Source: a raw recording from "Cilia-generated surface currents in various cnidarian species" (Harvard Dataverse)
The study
The authors applied concentrated suspensions of fluorescent beads to live cnidarians of many groups (corals, anemones, octocorals, hydrozoans, jellyfish and others) and filmed them to trace any water movement along the body surface. There are usually three specimens or colonies per species, with no recorded treatments or controls.

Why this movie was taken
It is one of three colony recordings listed for this colonial stony coral, whose polyps sit in tubular skeletal cups. Beads are 63-75 µm; when they were applied is not recorded. Magnified colour video under red fluorescence lighting: beads are bright dots, clumps or clouds, and discs when out of focus. Cilia are not labelled and no tissue stain is recorded. Orientation is unknown; other objects may be substrate, dish or tools, and a round black border is the edge of the optics. 300 frames, 0.1001 s apart, from 14.0 to 43.9 s of a 44 s video, overlapping the part the authors tracked; one frame in 3 kept, shrunk 4.50x, margins cropped. About 15 µm per pixel (inferred). Beads can also move by sinking, leftover flow or the animal's own movements, and can stick in mucus; whole-view shifts and focus or brightness changes can come from the camera or operator.

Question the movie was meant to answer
Do beads move along the coral's surface, and if so where, in which direction and how fast?

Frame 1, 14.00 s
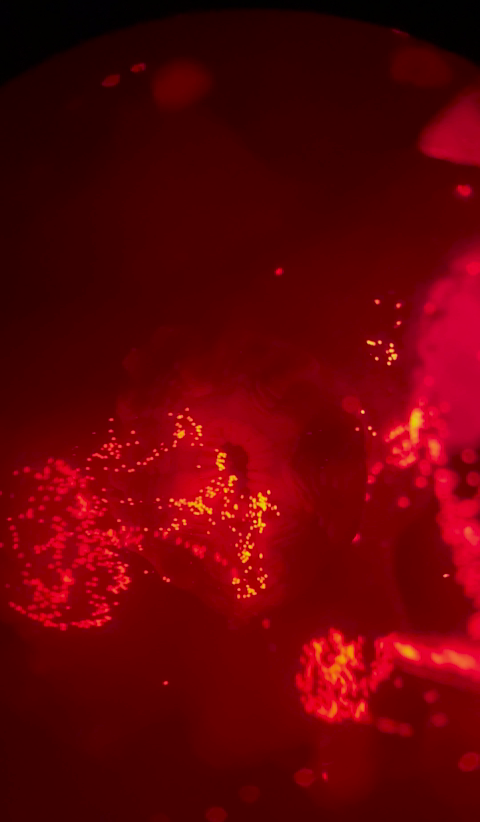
This is a colony of the sun coral *Tubastraea coccinea*, whose polyps each carry a ring of tentacles around an oral disc with a slit-like mouth, all covered by continuous epidermis over a skeletal cup. The species lacks symbiotic algae and lives mainly on captured zooplankton [PMC7042732], so moving particles over its surface matters for both feeding and cleaning. In other corals, epidermal cilia drive water and mucus along the surface, toward the mouth or off the edge. Here cilia are unlabelled and too small to see, so the beads must report any flow they drive.

One polyp faces us, with faint radial folds, probably mesentery insertions, around a dark slit that is probably the mouth. The slit is nearly 1 mm long, widest at one end and narrowing at the other. Sharp beads lie beside it and in patches and strings across the disc, and one strand runs from near its narrow end toward the disc margin. They probably rest on or just above tissue, perhaps held in mucus. Denser, rounded bead masses sit beside the polyp and next to a rod-like object that may be a delivery pipette; streaked beads there hint at motion, possibly from injection. The disc is spread open, which is all I mean by expanded: no extended tentacle ring is visible. A single frame cannot show whether this surface is transporting anything.

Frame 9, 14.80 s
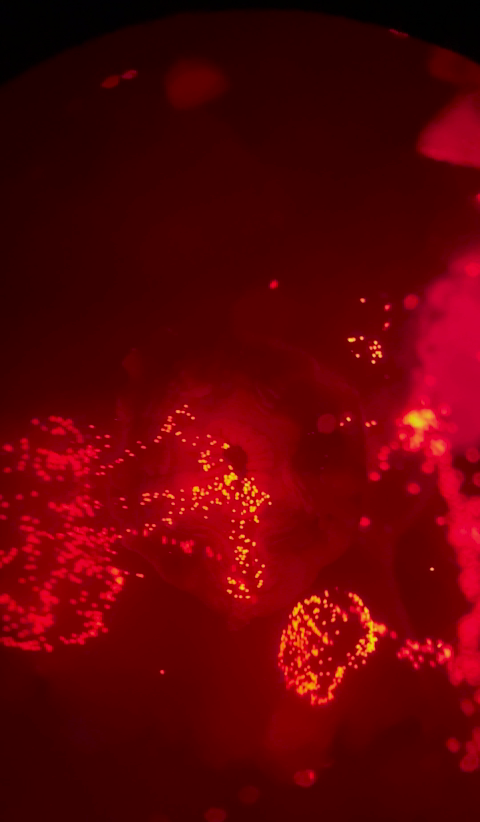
The polyp stays expanded, with its mouth opening and disc outline essentially unchanged, so neither the bead pulse nor the nearby jet provokes a visible contraction. Most bead motion here is imposed from outside. The rod withdraws, confirming it is a pipette, and its last puff opens into a hollow, bead-lined shape, as a jet does when it rolls up into a vortex. The rounded masses are therefore delivered bead clouds, not coated tentacle tips.

Loose beads in several places move by up to about 0.3 mm in 0.8 s: a small group beyond the disc drifts toward the polyp, while the cloud on the opposite side spreads farther from it. Leftover injection flow probably explains this. Beads beside the mouth and along the disc strand shift much less, consistent with slow water near tissue or light mucus adhesion. Some beads on the cloud side slide away from the mouth, but toward that cloud, so ciliary transport cannot yet be separated from the jet's wake.

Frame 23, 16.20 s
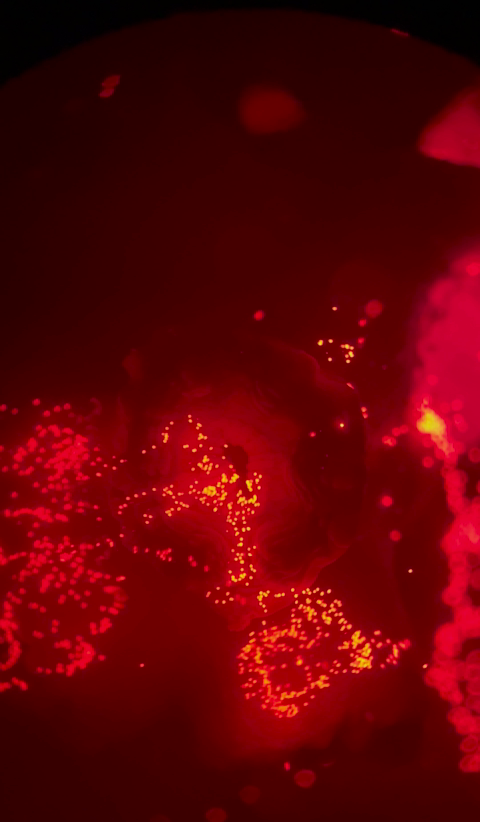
The polyp stays open and still, with its mouth and the folds of its disc in place, while the water around it is still driven mostly by the injection. The newer hollow bead cloud roughly doubles in area, and its leading side advances about 0.6 mm to the polyp's margin, as expected of a spent jet spreading near a surface. The older cloud across the polyp separates into two lobes, consistent with a vortex pair.

The loose group beyond the disc and single beads in open water drift the same way, at roughly 0.2-0.35 mm/s, whereas a blurred particle at another depth moves the opposite way. This could point to a recirculating cell in the dish, not cilia alone.

Over the disc, beads move more slowly and less uniformly. A few beads at the outer end of the strand spread along the margin toward the old cloud, but most beads in the strand already creep toward the mouth, averaging only about 0.03-0.06 mm/s. On the old-cloud side the average shift is as small and also slightly mouthward. Beads rearrange individually, which argues against firm mucus binding. None visibly enters the mouth. So slow an inward drift could be a weak ciliary current or the jet's wake.

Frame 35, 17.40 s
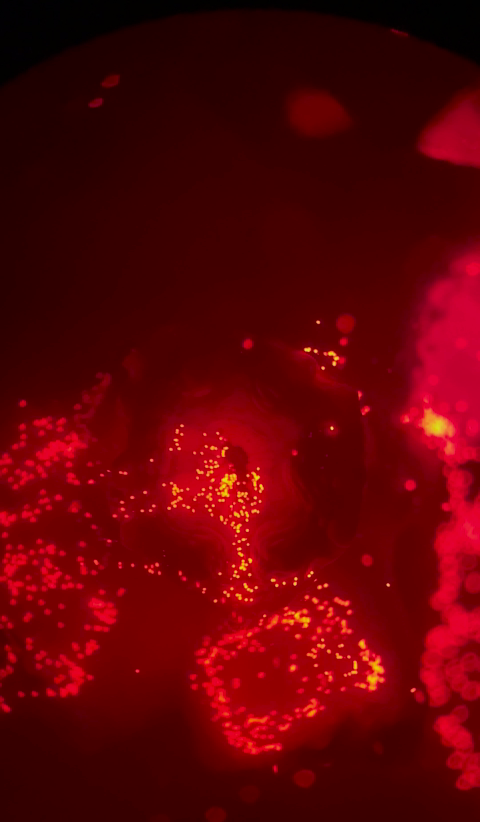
The polyp still does not contract: its mouth stays open and the disc folds hold their place while the fresh bead cloud opens alongside into a wide, nearly empty ring. The ring's outer edge travels roughly 0.8 mm in 1.2 s, so leftover jet momentum still outpaces anything the epidermis could plausibly be adding.

Nearer the tissue, beads begin to close on the mouth from different sides of the disc. In the strand they creep mouthward at about 0.08 mm/s on average, while beads at its outer end shift little and newcomers from the jet's edge join there. On other sides of the disc, beads also approach the mouth at about 0.07-0.11 mm/s on average, and single beads faster. The loose group beyond the margin drifts at similar or higher speed, so ambient flow suffices for any one side, but one uniform current cannot push beads inward from opposite sides. Cilia beating mouthward, an eddy, sinking beads or suction into the mouth could all do this. Beads look somewhat denser beside the mouth, yet none visibly enters.

The blurred body moving against the drift also wobbles repeatedly, so it may be a small swimming animal, making it poor evidence for the recirculating cell I proposed earlier.

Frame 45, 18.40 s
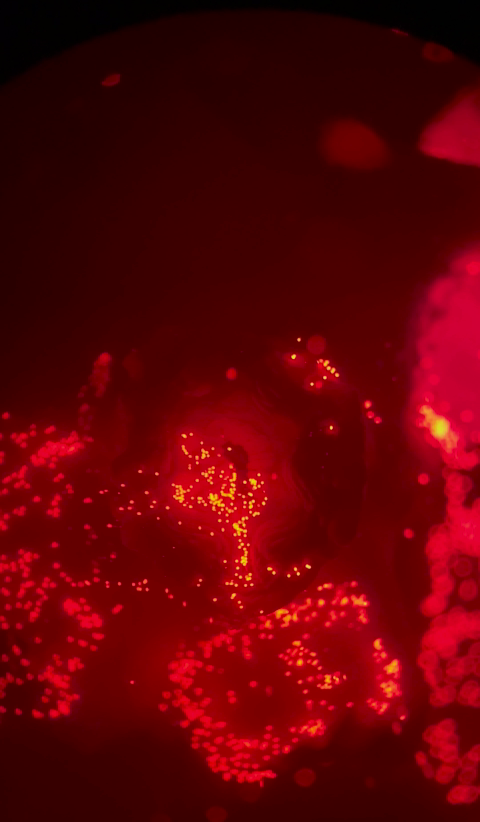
The polyp stays open and quiet while beads keep creeping toward its mouth across the disc, beneath faster water. Out-of-focus beads, probably higher up, cross beyond the disc margin at about 0.5-0.6 mm/s. The sharper loose group below them manages roughly 0.2-0.4 mm/s in the same direction, and one sharp bead near the margin hardly moves. Water dragged over a still surface slows like this, so much of the motion away from the tissue is probably passive shear.

Shear from one stream does not explain the disc itself, where beads on different sides approach the mouth at once. The strand closes in at about 0.08 mm/s, although its outermost beads have nearly stopped, and a short row at the margin moves about 0.15 mm inward. Beads on the opposite side advance at about 0.05 mm/s. Within about 0.5 mm of the mouth no direction prevails, and none visibly enters. Weak ciliary transport fits this pattern, but so would an eddy or beads sinking down a sloping disc.

The spent jet's ring keeps widening, mostly away from the polyp, and is breaking into two hollows, as a decaying vortex might.

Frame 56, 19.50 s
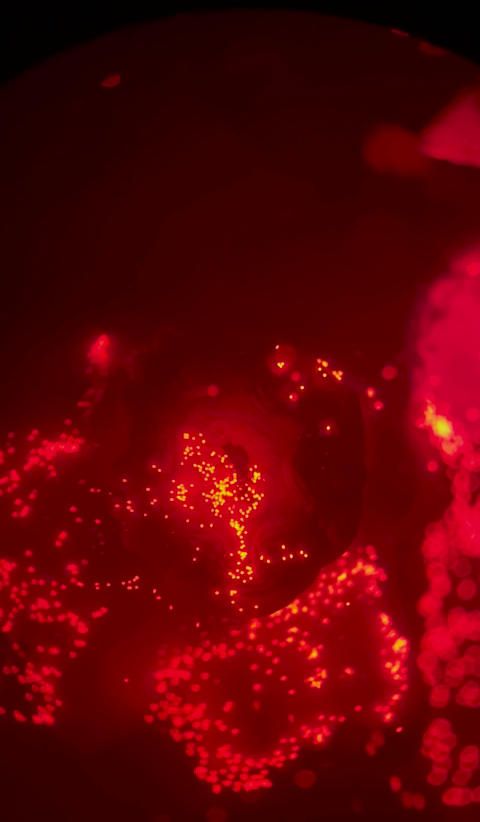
The polyp holds its expanded posture, and its raised rim now appears to separate two water regions. The spent jet's nearest lobe advances about 0.6 mm alongside the polyp, but its beads end abruptly at the disc margin. The rim therefore probably hides beads passing lower, beside the column, so this cloud is a poor probe of flow over the oral epidermis. Beads also scatter into its hollows, as expected when a vortex decays.

Above the disc, beads converge on the mouth region from all around. The short marginal row slides inward at about 0.2 mm/s, the strand at about 0.1 mm/s, and sparse beads on the opposite side at about 0.1 mm/s. The neighbouring lobe moves roughly the same way as the row and faster, but it cannot also drive the beads coming from the other side. Mouthward ciliary transport is therefore plausible, with sinking, an eddy or suction as alternatives. Beads beside the mouth shift little, some of them slightly away from it, and none visibly enters.

Beyond the margin, the loose group splits: some sharp beads drift about 0.3 mm while others barely move. Because similarly focused beads differ, contact with tissue or mucus may explain the slow ones.

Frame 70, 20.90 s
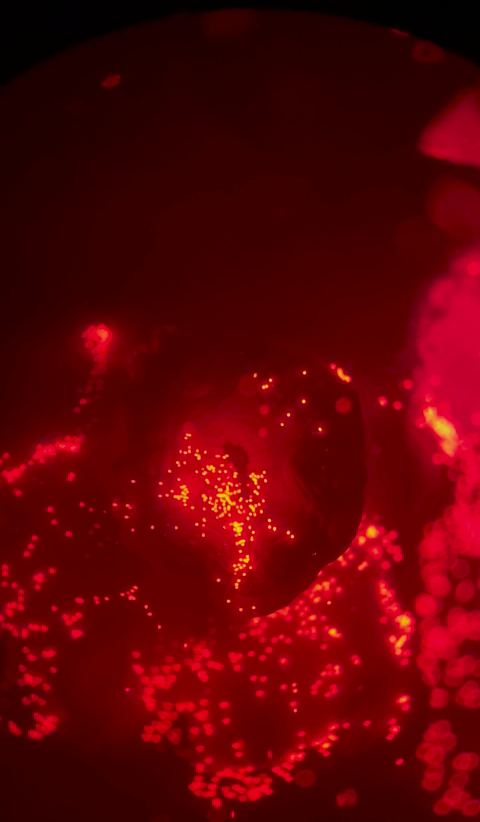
The polyp stays open and still, and its disc keeps gathering beads inward from every side, so no single current can be crossing it. The short marginal row advances by about 0.35 mm toward the mouth, and its leading beads close on the side of the strand. The strand itself also creeps inward at about 0.1 mm/s, although the two beads beyond its outer end, at the disc margin, hardly move. The row moves slightly faster than before, whereas the spent jet's lobe beyond the rim slows to roughly 0.3 mm/s as its hollow fills with scattered beads.

Entrainment by that lobe therefore explains the row less easily, and mouthward ciliary transport gains plausibility. A small eddy, sinking or different bead heights could contribute.

Sharp beads in the loose group also approach the disc, by 0.4-0.5 mm, while a bright clump lingers at the margin, perhaps held by tissue or mucus. Close to the mouth the inward movement fades: on two sides of the slit, beads edge away from it at about 0.05 mm/s, and none visibly enters. Beads thus converge on the mouth region rather than on the opening itself.

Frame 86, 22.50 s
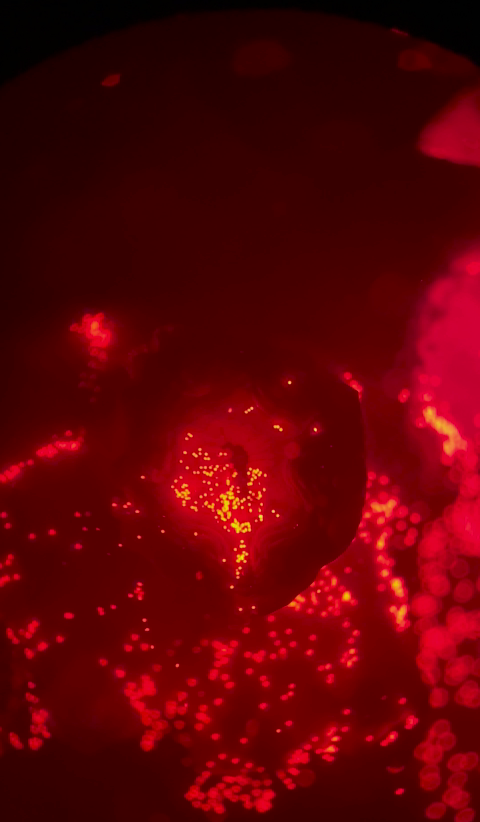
Beads go on converging on the polyp's mouth region from several sides, and the fastest now come from the sparse side of the disc. There, opposite the strand, beads travel about 0.5-0.7 mm toward the mouth at roughly 0.3-0.4 mm/s. The strand slips inward by about 0.12-0.15 mm, neighbouring beads follow by 0.2-0.35 mm, and the patch's far flank draws in only slightly. One uniform current cannot push beads in opposing directions.

Cilia beating toward the mouth would explain this, as described in other corals: in black corals, ciliary flow near the surface runs at a few tenths of a millimetre per second and can carry particles to the mouth [PMC13319206]. Beads sinking down a sloping disc, an eddy or gentle suction through the mouth remain possible; the rim shows no obvious contraction.

Transport is uneven: two beads near the margin stay put, probably touching tissue or mucus. Beads gather beside the slit, where movement is slow and mixed in direction, but none visibly enters. Outside the rim, the jet cloud still drifts and disperses independently.

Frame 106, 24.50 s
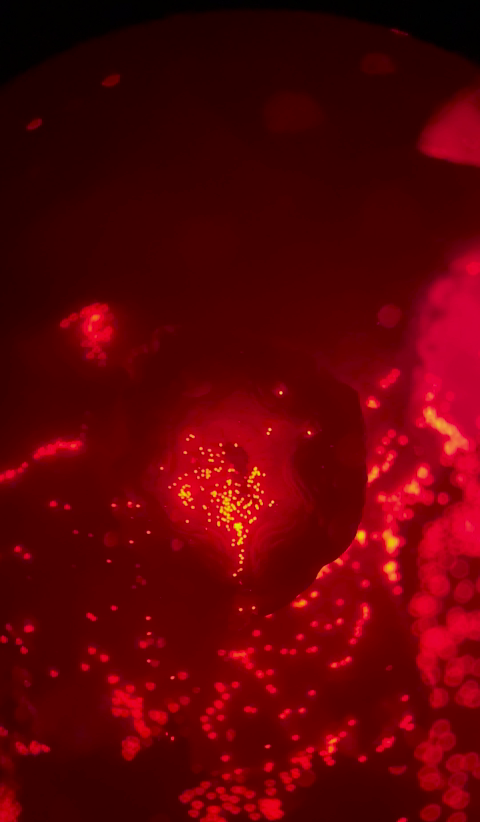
The polyp stays expanded and its disc keeps drawing beads inward, though more slowly and mainly from the periphery. Two beads opposite the strand leave the outer disc and apparently merge with those near the mouth, while two others on that side creep inward by about 0.15-0.2 mm. Across the mouth, the strand narrows toward single file and its beads shift inward at about 0.05 mm/s. Cilia carrying beads along a fold in the disc could produce this, as could beads settling into the groove.

Near the mouth, transport stalls and partly reverses. On two sides of the slit, beads edge away from it at about 0.04-0.05 mm/s, so inward and outward movement meet a few tenths of a millimetre from the opening. Outflow from the mouth or a small ciliary eddy would do this. A few faint beads stay fixed along the slit's edge, perhaps lodged there; none is seen to pass inside.

Outside, beads still stream alongside the polyp, one bright clump covering about 1 mm at 0.5 mm/s, and many disappear at the rim, probably passing beneath it. A pair at the disc margin stays fixed despite this faster flow nearby, supporting adhesion or sheltered water there.

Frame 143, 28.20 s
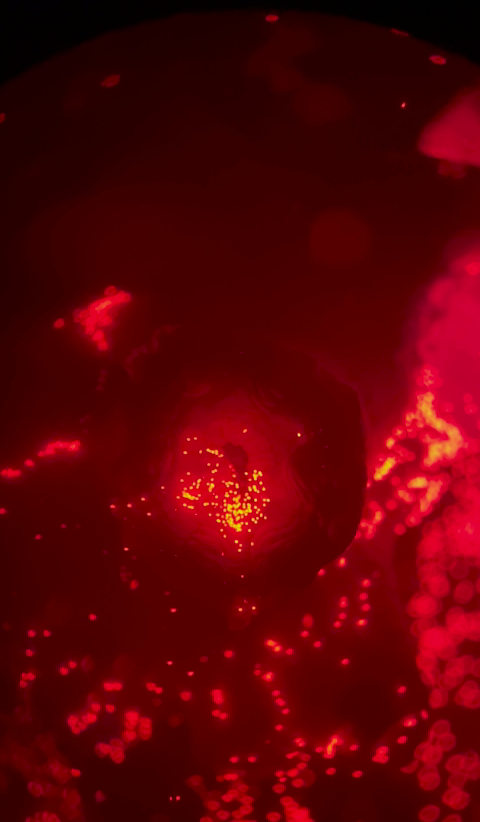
The polyp stays expanded and continues to gather beads from opposite sides of its disc, though they collect around the mouth rather than in it. From the sparse side, beads that had left the outer disc reach the slit's edge, moving at roughly 0.2 mm/s, and another follows from the margin; the outermost sharp bead there advances only about 0.15 mm. Across the mouth, most of the strand draws inward by about 0.3 mm and merges into the patch, leaving its outermost bead almost fixed.

The slit's narrow end runs down to the patch, and the densest accumulation lies about 0.4 mm beyond that end. There, slow inward movement from the strand meets beads that edge away from the slit on other sides at about 0.03-0.04 mm/s. Such a stagnation zone would suit two opposed ciliary tracts, or inward transport meeting an outflow from the mouth. A mucus-lined groove or passive settling into a depression could look similar. No bead visibly enters the mouth.

Outside the rim, beads still stream past at about 0.4 mm/s, while the marginal pair stays put. The disc's opposing motions therefore do not simply copy this stream, which keeps local ciliary transport plausible.

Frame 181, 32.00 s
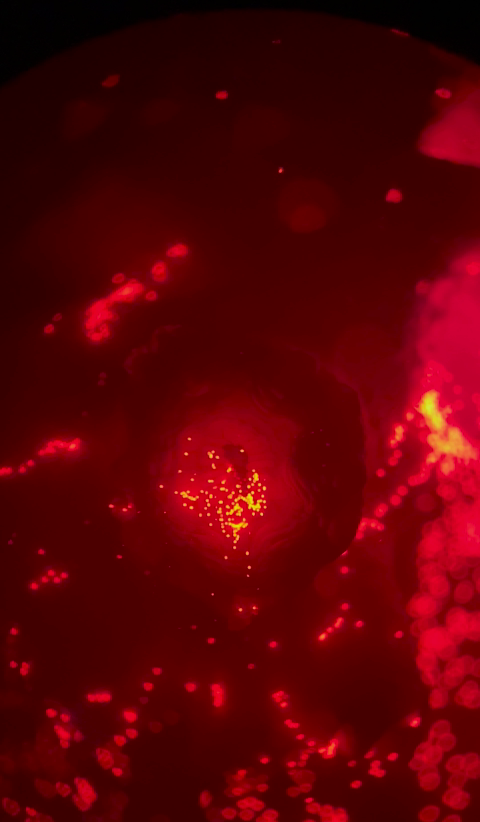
The polyp stays expanded, but its disc now shows traffic both toward and away from the mouth, which weakens the simple picture of inward ciliary collection. On the side opposite the main patch, an isolated bead moves about 0.9 mm mouthward, speeding up to roughly 0.4-0.5 mm/s near the end, and reaches the open part of the slit. It lies over the opening as the interval ends, so ingestion is not shown. Its acceleration suggests that it entered a faster current close to the mouth. The densest part of the patch shifts about 0.25 mm back toward the mouth, and beads on the cloud-side flank still drift slowly inward.

At the patch's far edge, however, two beads leave steadily for the disc margin, travelling about 0.7 mm (nearly 0.2 mm/s) and 0.3 mm, while a neighbour barely moves. Such local divergence could reflect separate ciliary tracts or outward cleaning, as known in other corals, but beads rolling down a curved disc would look similar.

Alongside the rim, beads stream the opposite way at roughly 0.4 mm/s, so this stream does not simply drag them outward. The marginal pair remains fixed, consistent with adhesion.

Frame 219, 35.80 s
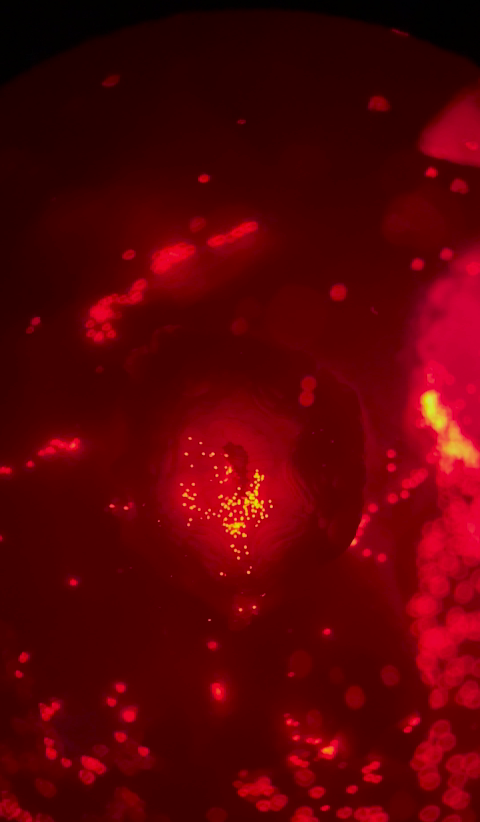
The polyp's disc now redistributes beads more than it collects them. On the cloud-side flank some beads still move 0.3-0.6 mm mouthward, but on other sides net inward movement has stopped. Beads close to the slit edge away from it at up to about 0.05 mm/s. A bead that reached the open part of the slit stays in view above it for about two seconds, and beads then pass to its other side rather than sinking in, so the mouth exerts no strong suction there. The patch loosens into a small peripheral group and a denser main group, with a clearer gap between them. At the mouth edge, beads shift sideways, one apparently by about 0.5 mm, though its track is uncertain in the crowd. A bead at the outer end slips roughly 0.3 mm toward the margin, while the pair there stays fixed. Diverging ciliary tracts or a weak outflow from the mouth could do this, but so could beads rolling off a raised area.

The water above remains strongly layered. A defocused bead pair crosses the rim over the disc at about 0.7 mm/s, in nearly the same direction as the sideways shift, so ambient drag may contribute to that movement. Beyond the polyp, another defocused bead passes the sharper clump in the opposite direction. Such counterflows at different depths suggest residual circulation, making ciliary transport still unproven.

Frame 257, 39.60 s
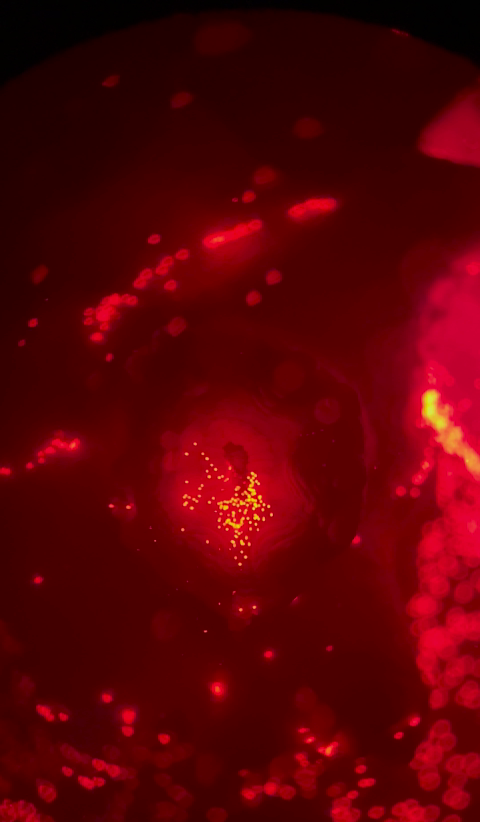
The polyp stays expanded with its mouth outline unchanged, while beads on its disc travel in two opposed directions within almost the same area. Several of those beyond the patch's outer edge, some of which had slipped outward before, return 0.2-0.6 mm toward the mouth. The recent outward slip was therefore not sustained, which fits steady rolling off the disc less well. Close to the slit, beads on two sides still edge away from it at about 0.05 mm/s. The two movements roughly cancel about 0.5 mm from the slit, where many beads linger and loosen into smaller groups. Weak ciliary tracts that oppose each other, or a slow outflow from the mouth with return flow around it, could explain this, as could small eddies or a shifting mucus film. No bead visibly enters the mouth.

The surrounding water still moves in opposing layers. Sharper bead clumps beyond the rim advance at about 0.25-0.35 mm/s and pull apart as their leading end outruns the nearly stationary trailing end. Defocused beads pass the other way at about 0.7 mm/s. Such stretching and counterflow point to persistent residual circulation, yet the disc beads travel far less and the marginal pair stays fixed, consistent with a slow boundary layer or mucus adhesion.

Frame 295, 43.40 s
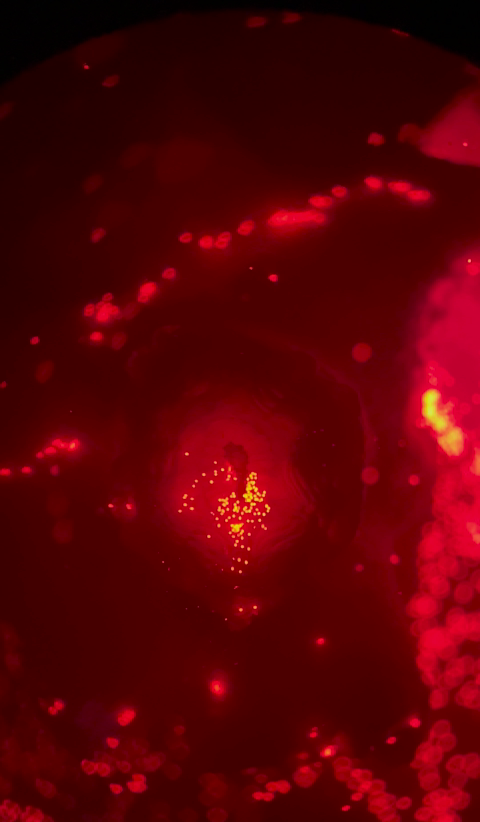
The polyp stays expanded and its mouth keeps the same outline, with beads still held on its disc in one uneven patch. Movement there is slow and mixed. Beyond the patch's outer edge some beads go about 0.3 mm outward while others return by up to about 0.4 mm, roughly 0.1 mm/s or less either way, and close to the slit beads on several sides edge away at about 0.03 mm/s. Weak ciliary transport or a creeping mucus film would fit, but so would small eddies. No bead visibly enters the mouth, so feeding is not shown. Yet the bead signal on the disc is now about a third below its level near 22 s, while fixed beads keep their brightness and few beads are followed off the disc. The flank has emptied without the patch gaining as much, so beads may be stacked or have slipped from view into the mouth or mucus.

Water beyond the polyp remains faster and sheared. The clump chain's head advances about 1.4 mm at nearly 0.4 mm/s and begins to curve, while its tail barely moves, drawing the chain into a thin string. Defocused beads nearby travel the other way at about 0.4 mm/s, slower than the similar beads noted before. The marginal pair stays fixed throughout. Residual circulation dominates away from the disc, and no consistent ciliary direction over the disc is evident in this interval.

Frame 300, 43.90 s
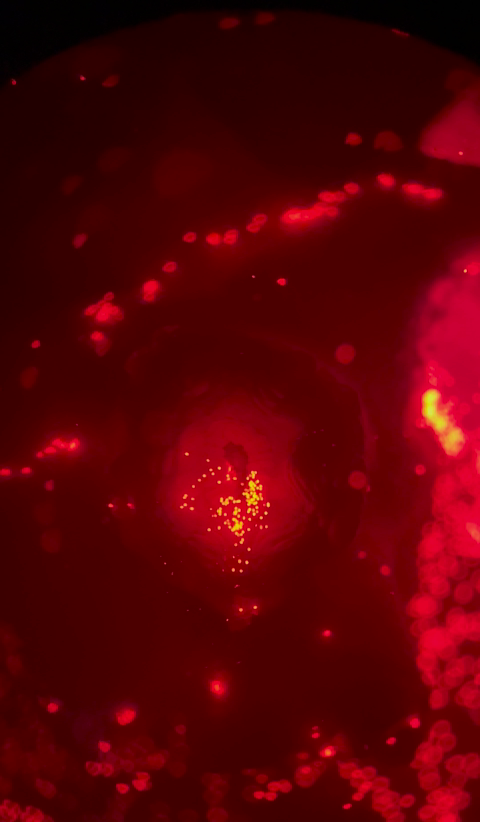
The polyp stays expanded, and over this last half-second its disc moves almost nothing. Most beads on the disc shift by no more than about a bead's width, no shared direction stands out and none visibly enters the mouth. Half a second is too short to reveal creep at 0.1 mm/s or less, so the stillness does not exclude slow mucus or weak ciliary transport. It does argue against a fast ciliary current across the bead patch at this moment.

The overlying water keeps moving. The head and middle of the clump chain advance at roughly 0.4-0.5 mm/s while its tail barely moves, and defocused beads pass the opposite way at about 0.5-0.9 mm/s. That spread means the slower beads in my last note do not show the counterflow fading; depth probably sets their speed. With the marginal pair still fixed, the disc probably lies in sheltered, slow water or under lightly adhesive mucus, beneath residual circulation that the polyp need not be driving.

